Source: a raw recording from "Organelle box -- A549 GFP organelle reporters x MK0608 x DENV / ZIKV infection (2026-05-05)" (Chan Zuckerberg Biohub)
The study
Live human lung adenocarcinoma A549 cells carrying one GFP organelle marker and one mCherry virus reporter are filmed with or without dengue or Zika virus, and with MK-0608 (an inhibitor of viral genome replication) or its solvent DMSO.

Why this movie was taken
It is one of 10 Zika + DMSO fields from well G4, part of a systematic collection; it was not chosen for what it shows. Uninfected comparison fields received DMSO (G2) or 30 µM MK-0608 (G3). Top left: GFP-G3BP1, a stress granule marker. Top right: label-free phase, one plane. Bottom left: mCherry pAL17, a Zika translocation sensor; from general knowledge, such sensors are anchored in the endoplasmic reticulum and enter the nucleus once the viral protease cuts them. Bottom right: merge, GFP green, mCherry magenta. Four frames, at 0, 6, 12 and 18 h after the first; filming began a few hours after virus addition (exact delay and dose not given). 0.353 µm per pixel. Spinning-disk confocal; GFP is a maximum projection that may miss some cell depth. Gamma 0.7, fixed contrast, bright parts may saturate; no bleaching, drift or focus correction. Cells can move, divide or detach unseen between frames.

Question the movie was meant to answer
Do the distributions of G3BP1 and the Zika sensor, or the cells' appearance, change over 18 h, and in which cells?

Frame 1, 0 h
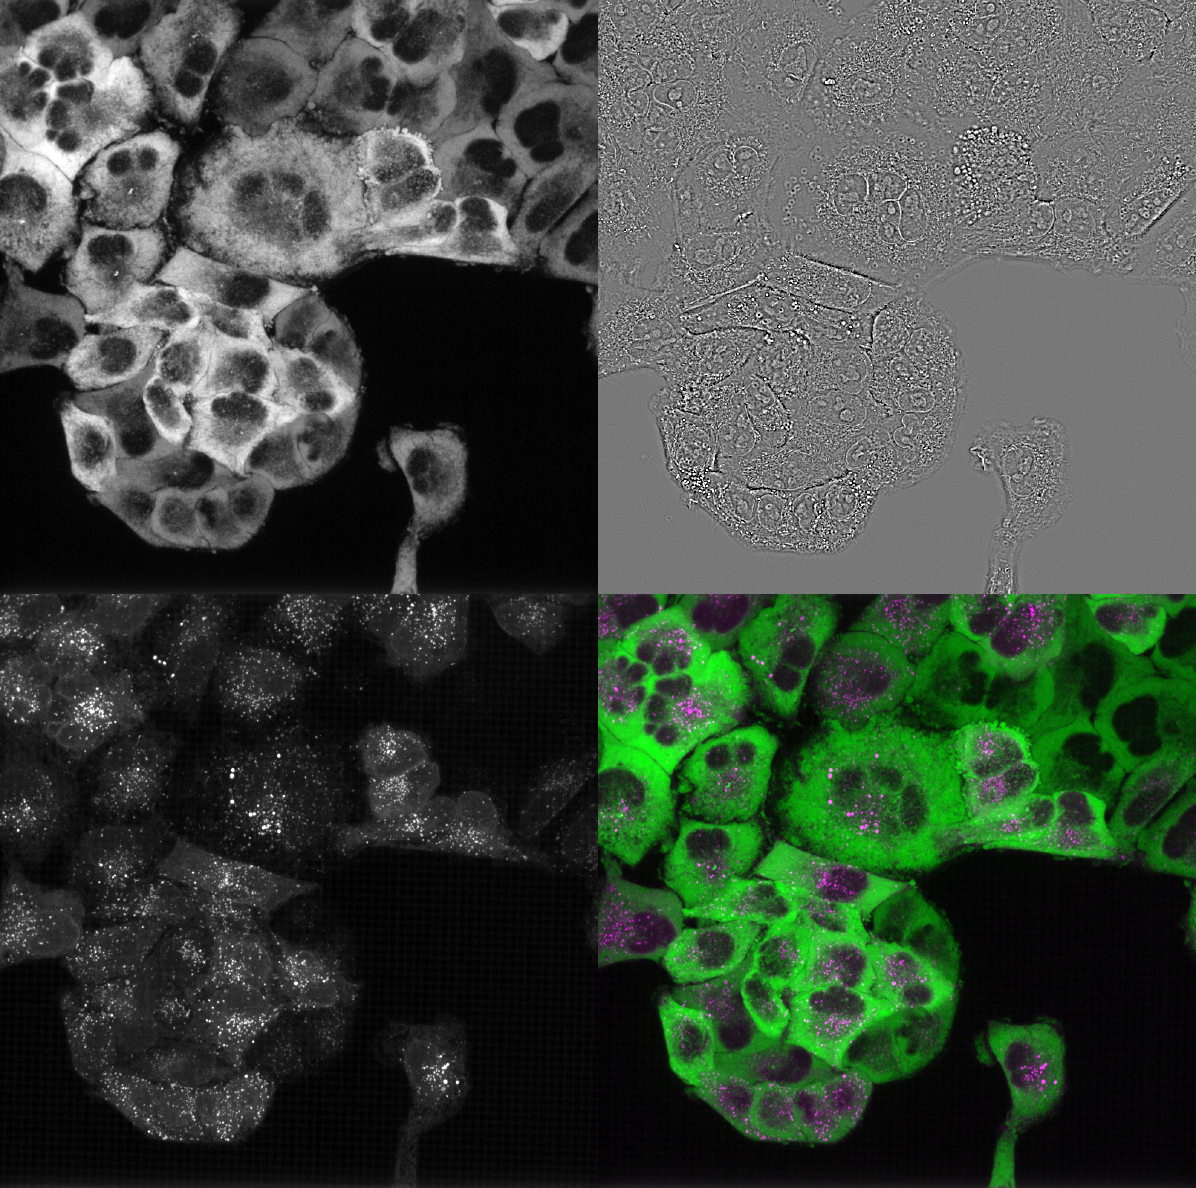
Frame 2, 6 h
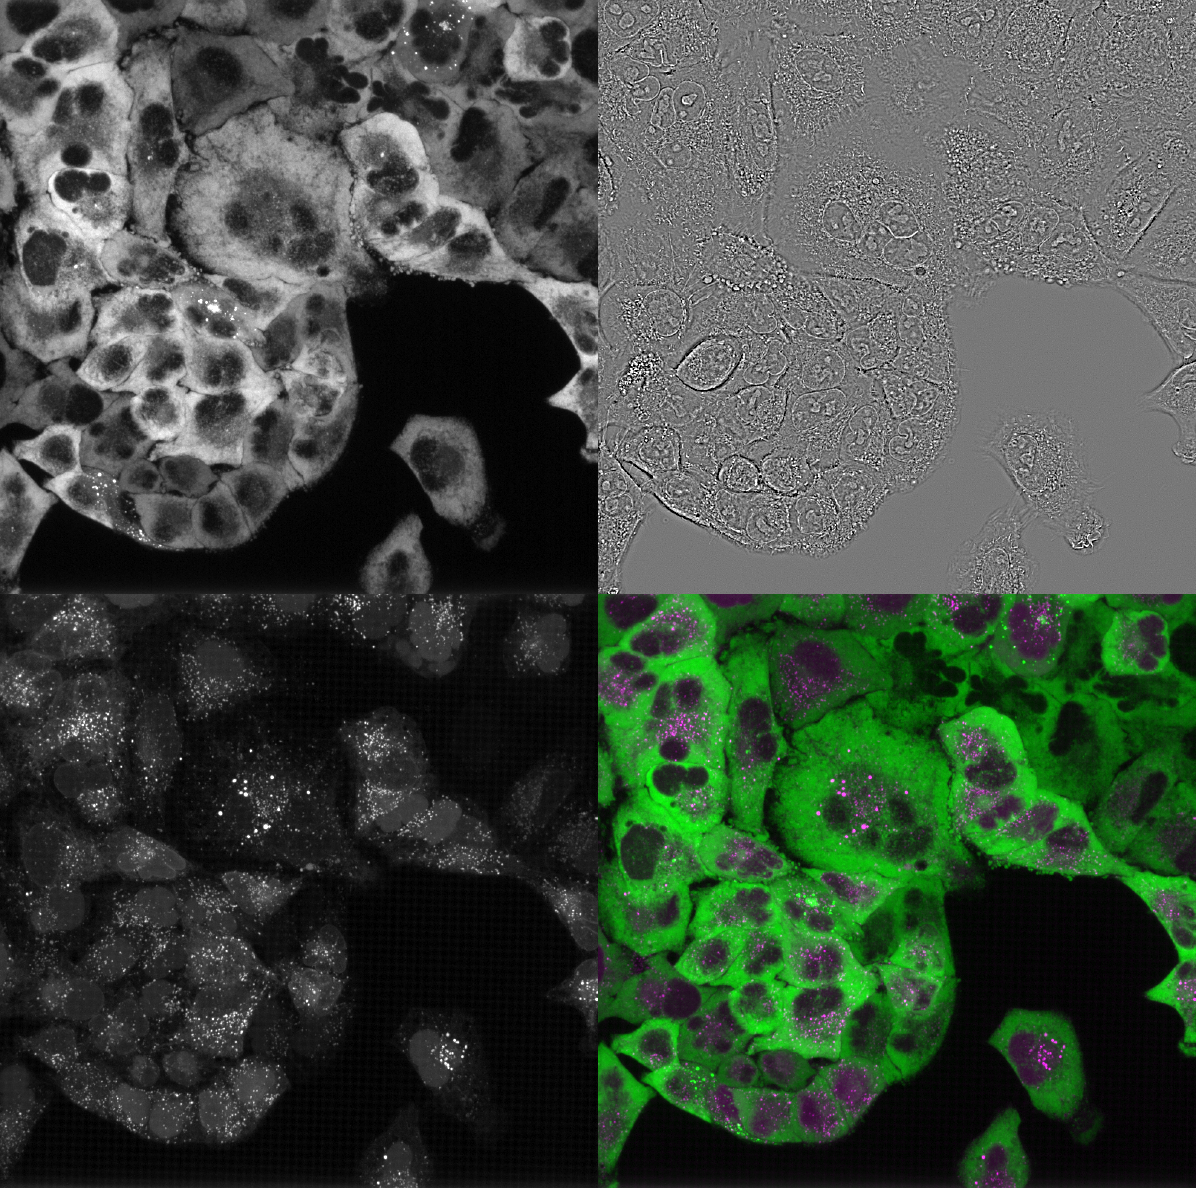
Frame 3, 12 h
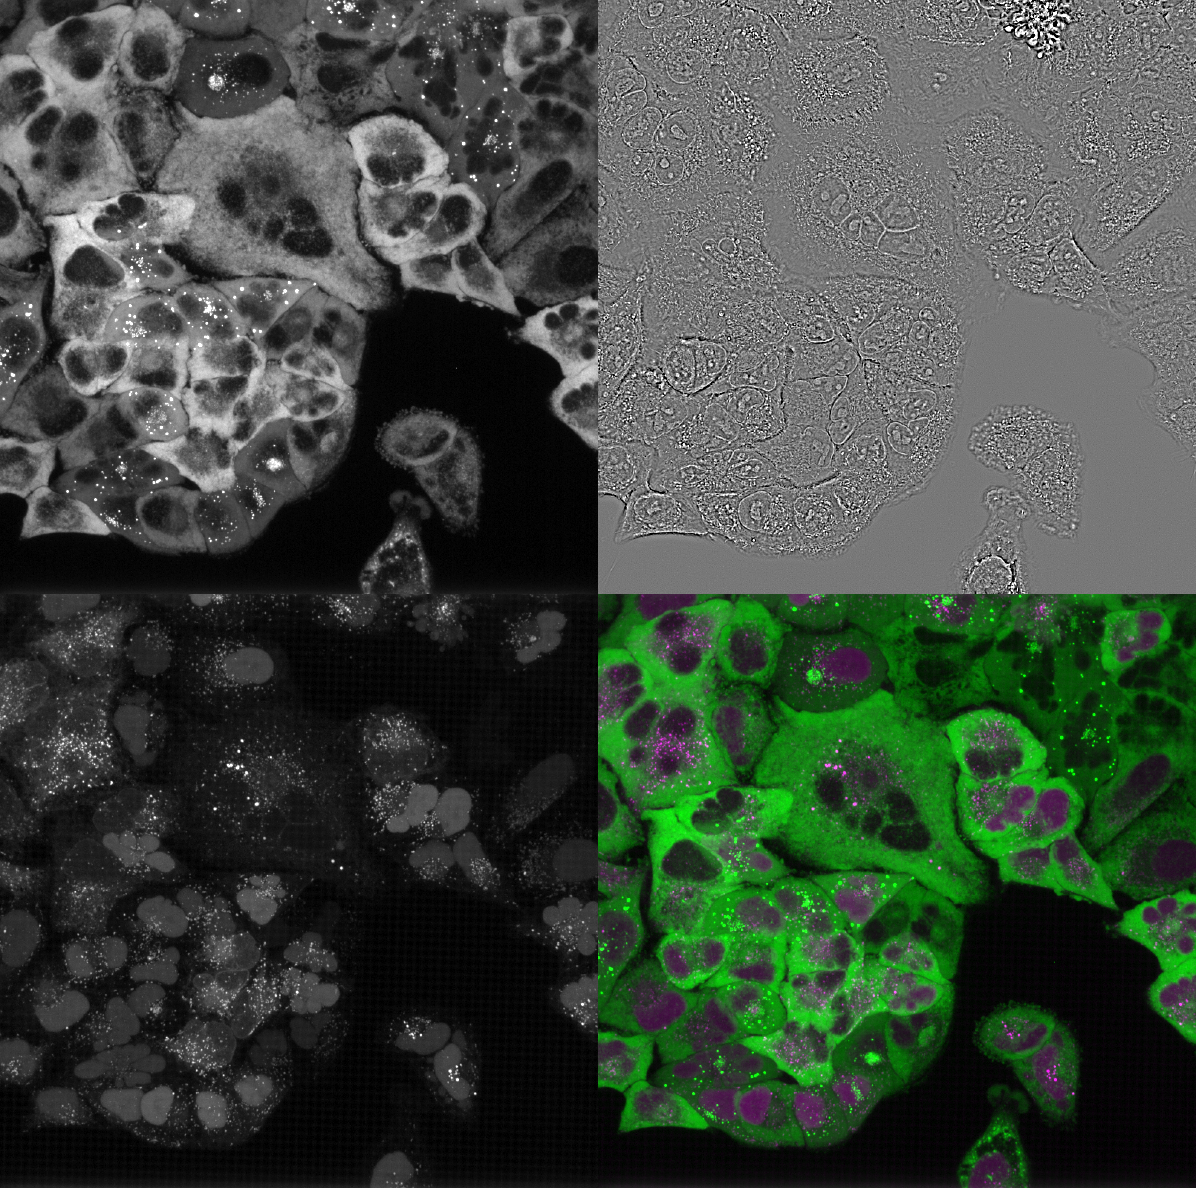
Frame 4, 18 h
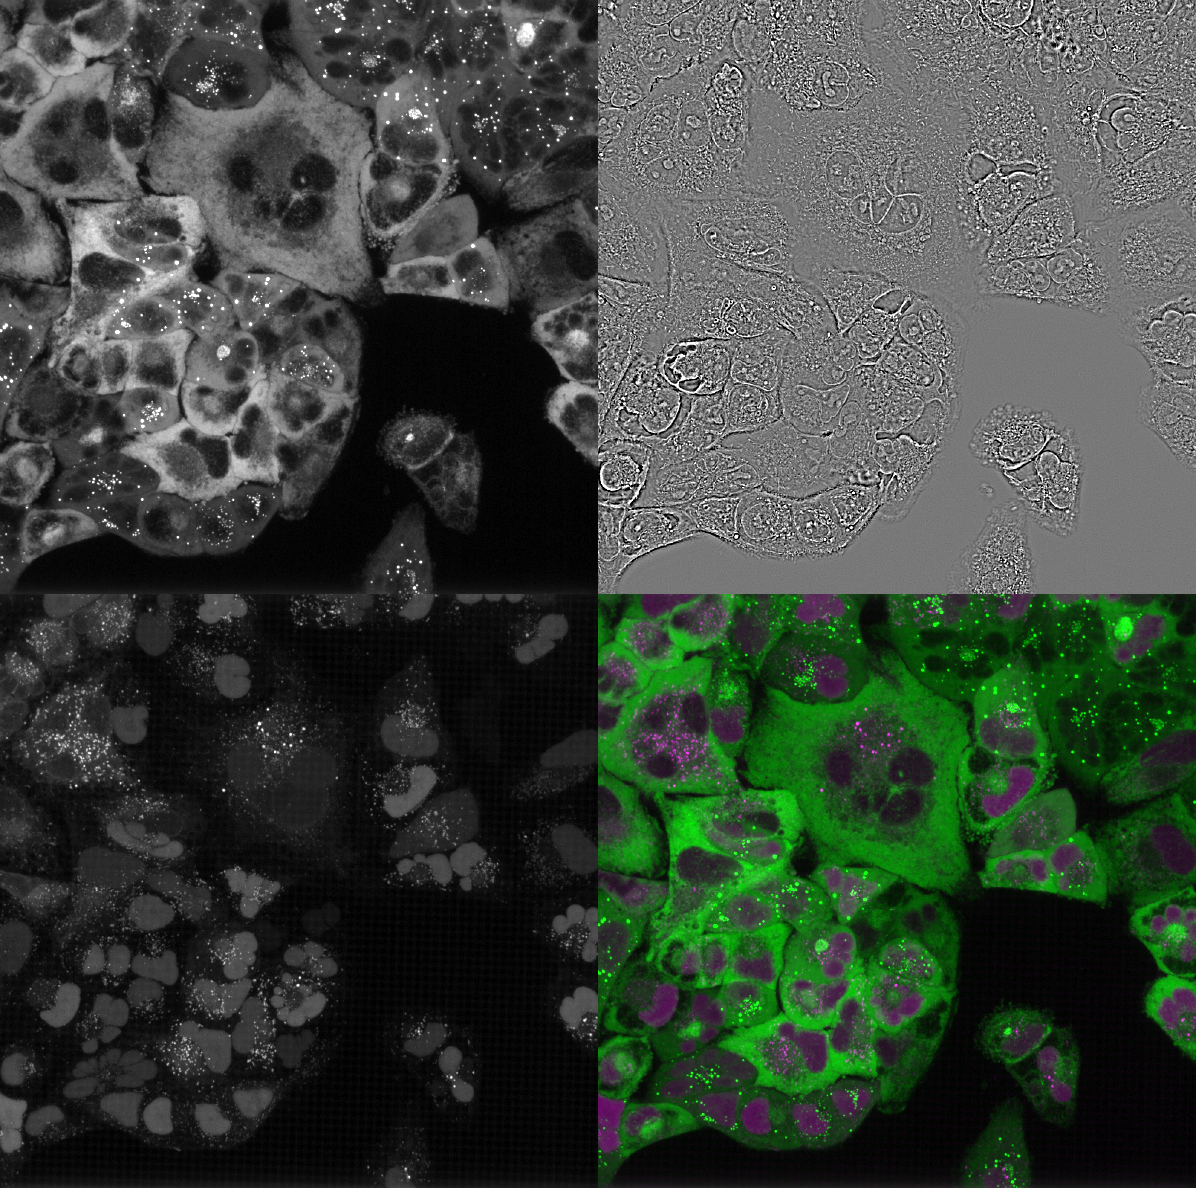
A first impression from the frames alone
Touching cells take opposite G3BP1 responses despite nuclear sensor in both. Seen: the strongly sensor-positive crescent-nucleus cell lacks obvious cytoplasmic granules at 18 h, while the cell above it, without clear nuclear sensor at 12 h, has both nuclear sensor and a granule cluster at 18 h. Inference: the later responder acquires granules at lower or equal sensor signal, so accumulated protease activity does not set the threshold. Early, strong infection may suppress condensation, while later infection meets a cell already primed by interferon. A transient granule phase in the crescent cell between frames is also possible.

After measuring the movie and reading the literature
Zika-infected neighbours differ in G3BP1 granules
Two touching Zika-infected cells did differ at 18 h, one with 19 G3BP1 spots and its brighter-sensor neighbour with 2, but among 133 infected-looking nuclei 77 had spots with no clear dependence on sensor brightness or earlier onset, so one such pair is what ordinary cell-to-cell variation gives.

What could not be tested comes first: onset order in tracked cells, interferon signalling, and the kind of granule. Six-hour gaps and missing markers prevent it.

The contrast the reader saw is real, in one pair. The upper cell, with little nuclear sensor at 12 h (66 against 43 in cytoplasm), has a nuclear level of 106 and 19 G3BP1 granules at 18 h. The crescent cell below reaches 215 and has 2 detected spots; bright spots lie on the shared border. Saturation does not explain it. The projection might miss depth, so granules outside its range remain possible.

Granules appear with infection: 9-12 rising to 98-170 per 10,000 square micrometres in four Zika fields of one well, against 5.5-8.3 in two uninfected fields.

Does sensor level or onset order them? My first set of positive nuclei was not specific, because uninfected fields gave as many, so I withdraw its finding that earlier cells are more granular. A rule calibrated to 5% false positives keeps 133 nuclei, 77 of them granular. Granules do not follow nuclear level (rho -0.07, p=0.42). Cells positive at 12 h are granular in 35 of 57, others in 42 of 76 (p=0.57). Close pairs disagree in 31 of 63, as in shuffled data. One discordant pair is thus expected.

Two measurements go against a fully random mixture. The nuclear/cytoplasmic ratio falls weakly with granules (rho -0.24, p=0.006), and the granular member is brighter in only 10 of 31 discordant pairs. A stricter cut of 48 nuclei leans the same way. Weak suppression in advanced infection is not excluded, but the reader's order effect is not shown and priming by interferon is untested. Nuclear brightness also depends on how much sensor a cell expresses, so it is not a clean measure of protease activity. The narrow claim that sensor level sets no sharp threshold is supported in these fields.

The reader missed a smooth G3BP1 body in the crescent cell's nuclear indentation at 6, 12 and 18 h. It may be G3BP1 at a replication site, as reported in Huh7 cells, or thicker cytoplasm.

The closest paper opened, PMC6613768, finds about 10% of fixed Zika-infected Huh7 cells with TIA-1 granules. Dengue-infected A549 cells differ in RNase L activation, and RNase L makes small G3BP1 bodies. What is left is a count against a live sensor in one well: a new case of known heterogeneity, of low interest.

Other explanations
1. Early strong infection suppresses granules; later cells are interferon-primed (reader): as a whole about 10%; some weak suppression with advanced infection alone about 30%. For: this pair, the inverse ratio correlation, 21 of 31 discordant pairs. Against: no significant early-late difference at any of three radii and three cut-offs (28/47 v 49/86 to 41/63 v 36/70 at the 5% cut), and no level correlation. Interferon untested.
2. A granule pulse missed between frames: about 35% for the crescent cell. None seen at four times, but gaps are 6 h. Untestable here.
3. G3BP1 held at a juxtanuclear replication site in the crescent cell: about 30% as contributor. For: smooth body at three frames; published G3BP1-dsRNA co-localisation (PMC6613768). Against: may be cytoplasmic thickness in projection; no viral stain; granular cells also have juxtanuclear clumps.
4. Granules are RNase L-dependent bodies: about 40%, compatible with the main reading; not separable by G3BP1 alone.
5. Projection, focus or identity swap creates the pair: about 7%. The archive's maximum projection may miss depth, so granules out of range in the crescent cell cannot be ruled out; projection can also merge overlapping neighbours' spots at the border. Reduction in size can hide very small granules.

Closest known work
Nearest: PMC6613768 (opened at passages). Zika-infected Huh7 cells, fixed at 24 h: about 10% have TIA-1 granules, 1-25% across markers; G3BP1 co-localises with dsRNA. Same: only some infected cells are granular. Differs: other cell line, fixed, no live sensor. Left as new: the granule share against a live Zika sensor in A549, 77 of 133 in four fields of one well.
PMC8177694 (opened at passages): dengue in A549; most but not all infected cells activate RNase L, with at most a small non-significant difference in viral RNA. Same: infected-cell heterogeneity. Differs: dengue, mRNA readout, no granules.
PMC7008361 (opened at passages): A549 with poly(I:C); RNase L gives small G3BP1 bodies and inhibits stress granules; granules can disassemble and reassemble in RNase L knockouts. No Zika.
PMC9640912 (opened at passages): protease-released nuclear reporter in live dengue infection; no G3BP1 passage found.
PMC7290589 (opened at passages): interferon pretreatment restricts Zika in A549; no granule measure in those passages.
PMC13497286 (opened at passages): live G3BP1 in MHV and SFV; granules dissolve with time. Not Zika.
PMC13517270 (opened, no matching passage): abstract describes juxtanuclear Zika replication compartments.

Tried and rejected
The first spot detector marked nuclear rims and matched uninfected fields; rejected. The stricter one recovers the visible granules.
The first positive-nucleus rule was non-specific. Its results are withdrawn as evidence: 160 nuclei; early 64% v late 45%, p=0.017, stratified p=0.018; 6 h-positive 34/55 v 52/105, p=0.18; pairs 44.7% discordant, and 35.3% with a 2-granule threshold, at the lower shuffled limit. Chance position matches were 14%.
A ratio cut at the uninfected 95th percentile kept only 48 nuclei, too strict; results given above. The smoothness classifier passed 133 nuclei at 18 h and few at 0 h, but it excludes merged nuclei, including the crescent cell at 12 h, and at its 2% cut it rejects the pair's upper nucleus.
Indented nuclei 47.5% granular v 60% round, untested; GFP level rho -0.11, p=0.17 (old set). Juxtanuclear-body counter 63-75 v 29-34 per field also catches granule clumps. One search refused.

